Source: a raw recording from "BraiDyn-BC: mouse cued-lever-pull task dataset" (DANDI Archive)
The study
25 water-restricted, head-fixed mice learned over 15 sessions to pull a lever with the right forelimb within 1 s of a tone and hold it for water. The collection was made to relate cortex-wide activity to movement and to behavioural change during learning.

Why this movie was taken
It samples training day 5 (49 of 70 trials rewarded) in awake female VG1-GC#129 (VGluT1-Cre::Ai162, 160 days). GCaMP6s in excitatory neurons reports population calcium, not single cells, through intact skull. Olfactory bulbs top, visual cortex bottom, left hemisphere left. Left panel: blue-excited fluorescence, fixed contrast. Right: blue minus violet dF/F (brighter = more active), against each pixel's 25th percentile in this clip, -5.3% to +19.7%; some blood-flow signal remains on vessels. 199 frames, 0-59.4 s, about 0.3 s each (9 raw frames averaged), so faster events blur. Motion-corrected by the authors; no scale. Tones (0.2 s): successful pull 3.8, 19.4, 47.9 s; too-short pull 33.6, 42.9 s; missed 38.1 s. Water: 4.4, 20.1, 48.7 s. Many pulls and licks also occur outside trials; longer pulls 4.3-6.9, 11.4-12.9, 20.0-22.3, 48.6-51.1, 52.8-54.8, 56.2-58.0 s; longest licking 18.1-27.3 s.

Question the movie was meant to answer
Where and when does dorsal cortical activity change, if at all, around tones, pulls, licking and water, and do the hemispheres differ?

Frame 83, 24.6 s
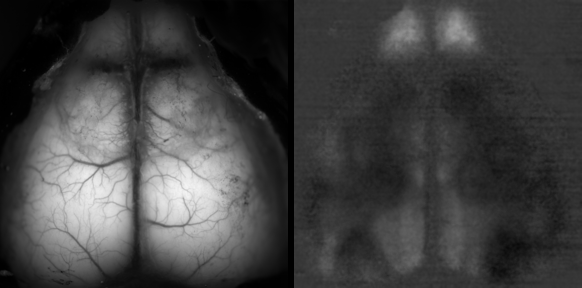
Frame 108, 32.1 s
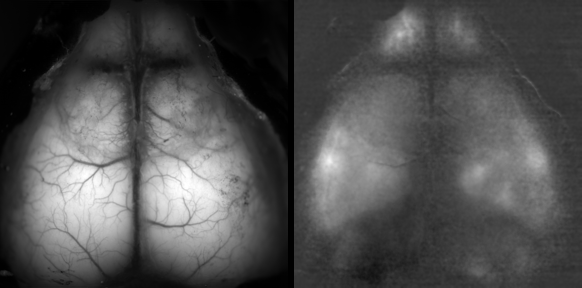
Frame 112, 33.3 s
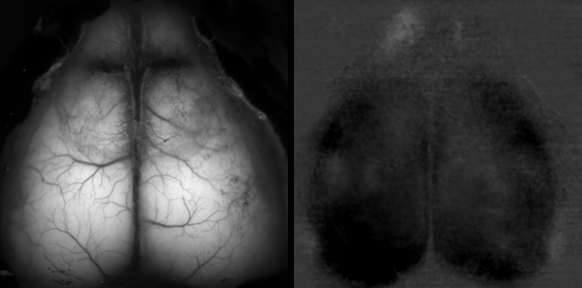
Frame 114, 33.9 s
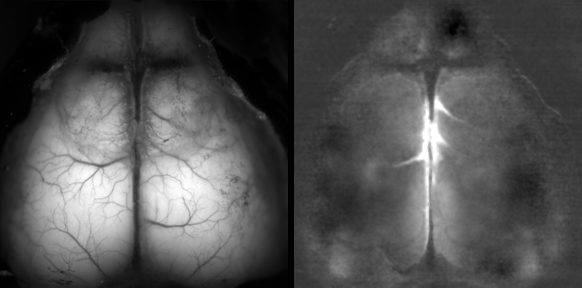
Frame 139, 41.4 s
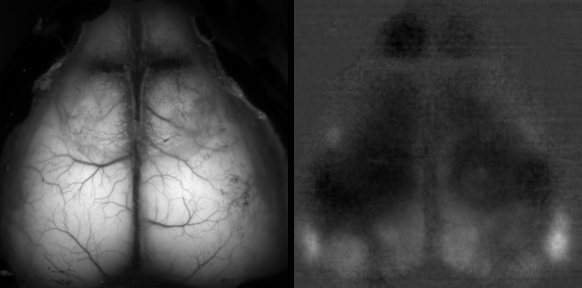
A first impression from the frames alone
The favoured olfactory bulb switches from left to right about mid-recording. Seen: the left bulb is the brighter or less suppressed one at 3.9, 10.2, 12.0, 25.2, 27.0, 30.3, 32.1 and 33.9 s, with the right bulb clearly low at 3.9, 12.0, 27.0 and 33.9 s. From 35.4 s the right bulb is favoured: it is almost the only active area at 37.2 s, stands out at 39.0 and 45.6 s, and the left is the darker one at 40.5, 42.3, 45.9, 47.4, 48.6 and 52.5 s. Both bulbs can still rise together after movement (21.9, 44.1, 50.7, 57.6 s). The notes described single dips but not this slow change of side. Inference: a slow, side-specific drive may sit under the shared movement-related rise, for example unequal nasal airflow or centrifugal input. One switch cannot show a cycle, and slow blood-volume or baseline drift is a serious alternative. 16.8 s slightly favours the right, so the early bias is not absolute.

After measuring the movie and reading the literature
Mouse's paired olfactory bulbs briefly stop moving together
In one of six one-minute recordings of mice, the two smell-processing bulbs, which otherwise rise and fall together, came apart for about ten seconds in favour of the left one and then moved together again with the right one favoured; why is not known.

The decisive tests of cause, namely airflow in each nostril, the raw violet channel, the whole session and nose video, could not be run, so what follows describes an event and does not establish its mechanism. It is one episode, in 1 of 6 movies.

The two olfactory bulbs of a mouse are fed by separate nostrils but in these recordings share their slow rises and falls. In this clip the sharing broke down once.

The first reader saw the favoured side pass from left to right. The late half is right: after 34.5 s the right bulb was relatively higher in 98% of frames, by 2.35 points of dF/F, with a change point at 34.8 s (p=0.0012 within the clip). The early half is not confirmed: the left was slightly favoured at 0-14 s and the right at 14-25 s. Between came about ten seconds strongly favouring the left (+3.11), with left-right correlation down from 0.96 to 0.44; it then returned to 0.96 with a constant offset. In absolute terms the right fell and the left held. Against the level predicted from cortex, however, both departed, left up and right down, and after 35 s mainly the left was low.

Could the processing have made it? Image shift is at most 0.08 px, flanking background is flat, and the sequence survives four baselines and mirrored regions in uncorrected blue. The zero line depends on the baseline; the shift does not. Averaging nine frames hides single sniffs and makes the one-frame lag at 25-34.5 s unreliable, but would not create a lasting offset. Excerpting matters: a one-minute clip cannot show a cycle or how rare this is. A vascular part is not excluded, as violet was only estimated.

It did not repeat in five other movies, two from this mouse: lowest ten-second correlation 0.68-0.95 against -0.10. Left-right peaks near pull or lick onsets (10 of 15, p=0.003, chosen post hoc) were absent in all five. Weaker slow asymmetries in two other mice speak against the event being wholly special.

The leading explanation, about 40% and inferred, is a brief shift in nostril-driven input. The nearest paper, PMC13116878, shows that plugging one nostril lowers ongoing calcium in the same-side bulb; it also found the opposite bulb unchanged, which fits poorly with the opposite departures here. Central modulation is the main rival. The human nasal cycle, 25 min to 8 h, is too slow.

The source-paper passages read describe a shared bulb signal resembling pupil dilation and no left-right comparison. Ten searches found no spontaneous bulb decoupling.

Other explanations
1) Side-specific central (centrifugal or interbulbar) modulation, ~25%. For: opposite departures of the two bulbs and peaks near movement onset in this movie. Against: onset locking absent in 5 of 5 others; cortex stayed symmetric; tight shared drive before and after.
2) Residual haemodynamic signal, ~20%. For: subtraction is simple, dips go below baseline, the bulbs are vascular, the lag is sub-second. Against: step as large in uncorrected blue; estimated violet change <1 point; parenchymal pattern. Needs raw violet, so not excluded.
3) Odour or air current on one side, ~10%. No data either way.
4) Motion, bleaching, light, display or baseline, <5%: checks.
5) Classical nasal cycle, <5%: human dominance lasts 25 min to 8 h (PMC5053491). A one-minute excerpt cannot show a cycle.

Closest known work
Nearest: PMC13116878 (opened, passages). Same: one-sided change of ongoing mouse bulb activity. Differs: nostril plugged by the experimenter, 40-80 min, two-photon, opposite bulb unchanged. Left as new: a spontaneous decoupling lasting seconds, with both bulbs departing in opposite directions.
PMC3610170 (opened, passages): global sniff-linked fluctuations in awake mitral/tufted imaging, and a discussion of unequal nares; no simultaneous left-right comparison found.
PMC5053491 (opened, passages): human nasal cycle; airflow, far slower.
PMC8422849 (opened, passages): two bulbs carry separate information under optogenetic input; no spontaneous activity.
PMC7378796, PMC13157005, PMC11540595: not opened, openings only.

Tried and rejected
Motion, duplicates, clipping; background and eroded ROIs; other baselines and mirrored rectangular ROIs; blue-only and estimated violet; hemisphere-wide bias via eight cortical pairs (M2 follows weakly, r=0.42); dependence on shared activity level (rejected for the late offset, but before 25 s L-R does vary with level, +1.08 to -0.59). Tested and dropped: onset-locked right-bulb suppression as a general feature (0 of 5 others); 'right falls, left simply holds' as the whole account. Raw ROI differences across movies are confounded by unequal gains, so gain-corrected residuals were used. Not possible here: raw violet, whole session, airflow, face video. Ten searches found no spontaneous bulb decoupling; only open literature.

